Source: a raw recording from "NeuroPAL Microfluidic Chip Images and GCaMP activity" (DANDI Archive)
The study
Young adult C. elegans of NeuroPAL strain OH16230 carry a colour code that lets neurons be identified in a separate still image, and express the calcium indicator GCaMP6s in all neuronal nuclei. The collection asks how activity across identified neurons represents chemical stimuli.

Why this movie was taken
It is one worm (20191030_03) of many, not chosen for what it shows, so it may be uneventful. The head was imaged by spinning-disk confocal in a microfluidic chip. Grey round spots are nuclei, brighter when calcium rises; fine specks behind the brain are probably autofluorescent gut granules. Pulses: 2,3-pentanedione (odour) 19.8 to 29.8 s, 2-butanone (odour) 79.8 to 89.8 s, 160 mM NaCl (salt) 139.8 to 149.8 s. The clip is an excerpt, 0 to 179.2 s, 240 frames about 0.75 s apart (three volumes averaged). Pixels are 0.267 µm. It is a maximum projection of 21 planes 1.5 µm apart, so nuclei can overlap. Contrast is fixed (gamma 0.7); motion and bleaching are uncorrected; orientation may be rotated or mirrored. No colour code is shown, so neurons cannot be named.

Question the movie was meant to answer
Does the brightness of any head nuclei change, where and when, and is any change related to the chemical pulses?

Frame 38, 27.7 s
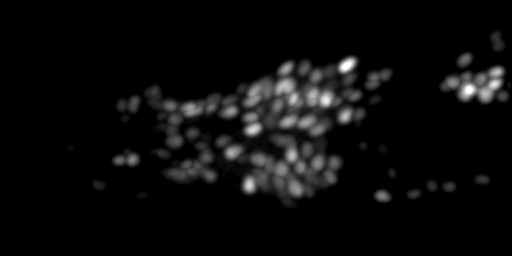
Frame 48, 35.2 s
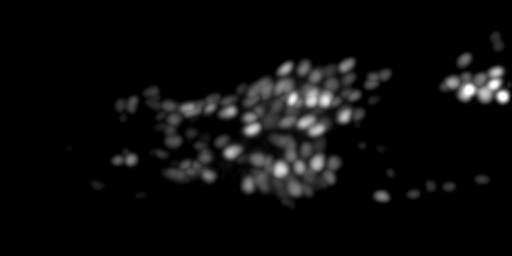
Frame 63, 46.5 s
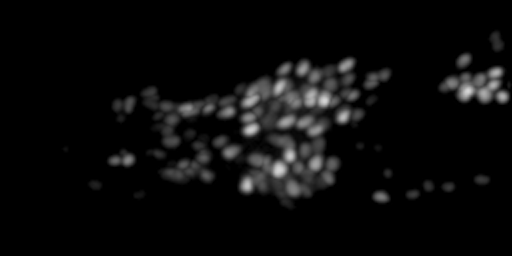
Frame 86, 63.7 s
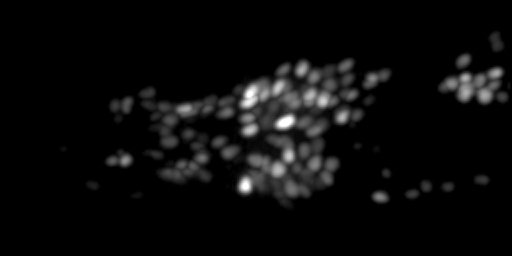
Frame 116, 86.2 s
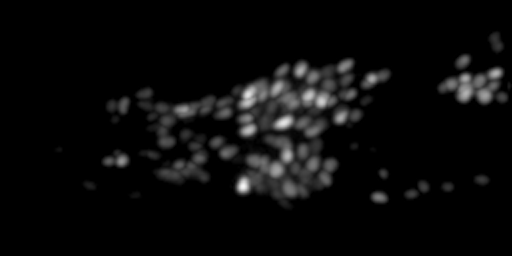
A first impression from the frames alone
Network departures begin near peaks of the rhythmic neuron. Seen: the rhythmic neuron peaks at about 26-27, 95 and 150 s. The three departures from the long-held state (two full, one partial) start at about 24-28, 95 and 149 s, and the return at 42-50 s brackets a peak at 45.7 s. Inference: the oscillator phase may gate when a switch can occur, with chemical edges only biasing it. That could explain why switches follow odour edges by several seconds and not at a fixed latency. Against this: only a few transitions, a cycle of about 13 s makes chance overlap fairly easy, and most peaks produce no switch.

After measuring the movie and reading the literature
Rhythmic neuron rises before three brain-state switches
In one worm a neuron that pulses about every 13.6 s was rising at each of the 3 moments when the brain began to leave its usual state, but 9 of its 12 pulses had no such departure and no other movie gave a significant match, so it is not shown that the rhythm decides when a switch can occur.

The decisive tests, many identified departures and stimulation at chosen phases, cannot be run here, and the one broad test I could run came out against a general rule: taking all five automatic transitions in this worm, closeness to the rhythm's peaks is no better than chance (p=0.80).

What is seen is narrower. A worm held still in a chip still runs through the internal states of crawling (PMC7014571). Here about a dozen nuclei brighten while five dim, from about 24 to 48 s, briefly at 94 to 104 s, and faintly near 149 s. One nucleus at the rear outer edge pulses throughout, 12 complete peaks about 13.6 s apart. At 3 of 3 departures it was rising, with its peak 1.6 to 3.2 s later by fitted onsets, or 3.0 to 5.2 s by an automatic rule. Nine of its 12 peaks had no departure. The return began 5 s before its peak.

Only 3.9% of rotations of the rhythm put all three departures inside the same window before a peak, but I chose that window after seeing them. Rotating the event times gave p of 0.26 to 0.29. The departures also follow chemical edges by 4.0, 4.6 and 9.0 s, so phase and stimulus are confounded. Coupling away from the switches was not detected, but my test would miss weak coupling.

None of five other movies gave a significant match. One had two departures near peaks of a cell I picked by eye; in another, the cell at the mirrored position was far from its peaks, though its neighbour was closer.

Could the processing have made it? Averaging three volumes limits timing to about 0.75 s, and slow calcium signals blur onsets, so the order of the earliest changes is uncertain. The maximum projection may merge nuclei at different depths. It would not easily produce opposite changes in separated groups, and cells beside the rhythmic one stay nearly flat. The excerpt cuts off a bright, partly saturated peak at the start and one at the end, so the peak-size comparison covers complete peaks only.

The likeliest reading is a head motor rhythm nested in the command cycle, as Kaplan et al. describe for SMD neurons, which also peak when reverse states end. Identity and shared drive are inferred. What remains unreported in what I read is a rise at the start of departures; the source papers could not be read.

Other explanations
1. Chance overlap as the whole explanation (about 25%). For: all five automatic transitions together are no closer to peaks than rotated ones (p=0.80); rotating event times gives p=0.26 for phase concentration and 0.29 for distance of the three A departures. Against: only 3.9% of rotations of the rhythm place all three departures within 3.2 s before a peak, though this window was set after seeing the events; post-hoc lag tests for A give 0.02 to 0.03.

2. Phase gate (about 8%). For: 3 of 3 departures on the rising flank. Against: 9 of 12 peaks have no departure, the positional match in rec_16006541 is near mid-cycle, the return begins 5 s before its peak, and no cell was perturbed.

3. Stimulus edges drive both (about 5% alone; may add to the best explanation). For: A onsets follow an edge by 4.0, 4.6 and 9.0 s. ROI 10 brightens near 23, 93 and 142 s. Against: the rhythm continues between pulses and the third lag is long. Three events cannot separate this from phase.

4. Artefact (about 2%). See the report for projection and averaging.

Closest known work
Nearest opened: PMC7014571 (Kaplan et al. 2020). Same: SMD and other head motor rhythms in immobilized worms nested in the brain-wide forward/reverse cycle; SMD peaks at the end of reverse command states; SMD silencing lengthens them; state changes alter the rhythm. What is left as new: the rising flank at the start of 3 departures, in one worm and untested as a rule.

PMC13661047 (opened). Same: chip-held worms with stimulus pulses, AVA/RME clusters and faster SMDD/SMDV clusters. Differs: no switch phase in the passages read.

PMC10617738 (opened). Same: turning-associated neurons gate evoked reversals. Differs: moving worms, touch, no slow rhythm.

PMC8560089 (abstract only): phase response of undulation, not state switches. PMC8570696 (abstract only): RIM and forward/reverse transitions, no rhythm phase.

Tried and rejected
Rotating event times, 10 shift p-values in five groupings: one below 0.05 (0.037, B departures plus return, phase concentration). Independent random times: one of 10 below 0.05 (0.03, A departures plus return).

Lag tests against random times: A range 0.028, A maximum 0.022, A two full only 0.08; B range 0.070, B maximum 0.012, B two full only 0.027. All were defined after seeing the events.

All automatic transitions against 15 regular cells in six movies, four of them in this movie: no p below 0.10; ROI 13 itself 0.80. This rule double-counts a few transitions whose onset is shared, and tests any transition, not only departures.

Cycle averages and cross-correlations outside switches: no significant coupling; low power, see above. Regularity ranking finds ROI 13 first in this movie. One script failed on an invalid trace fit and was rerun.

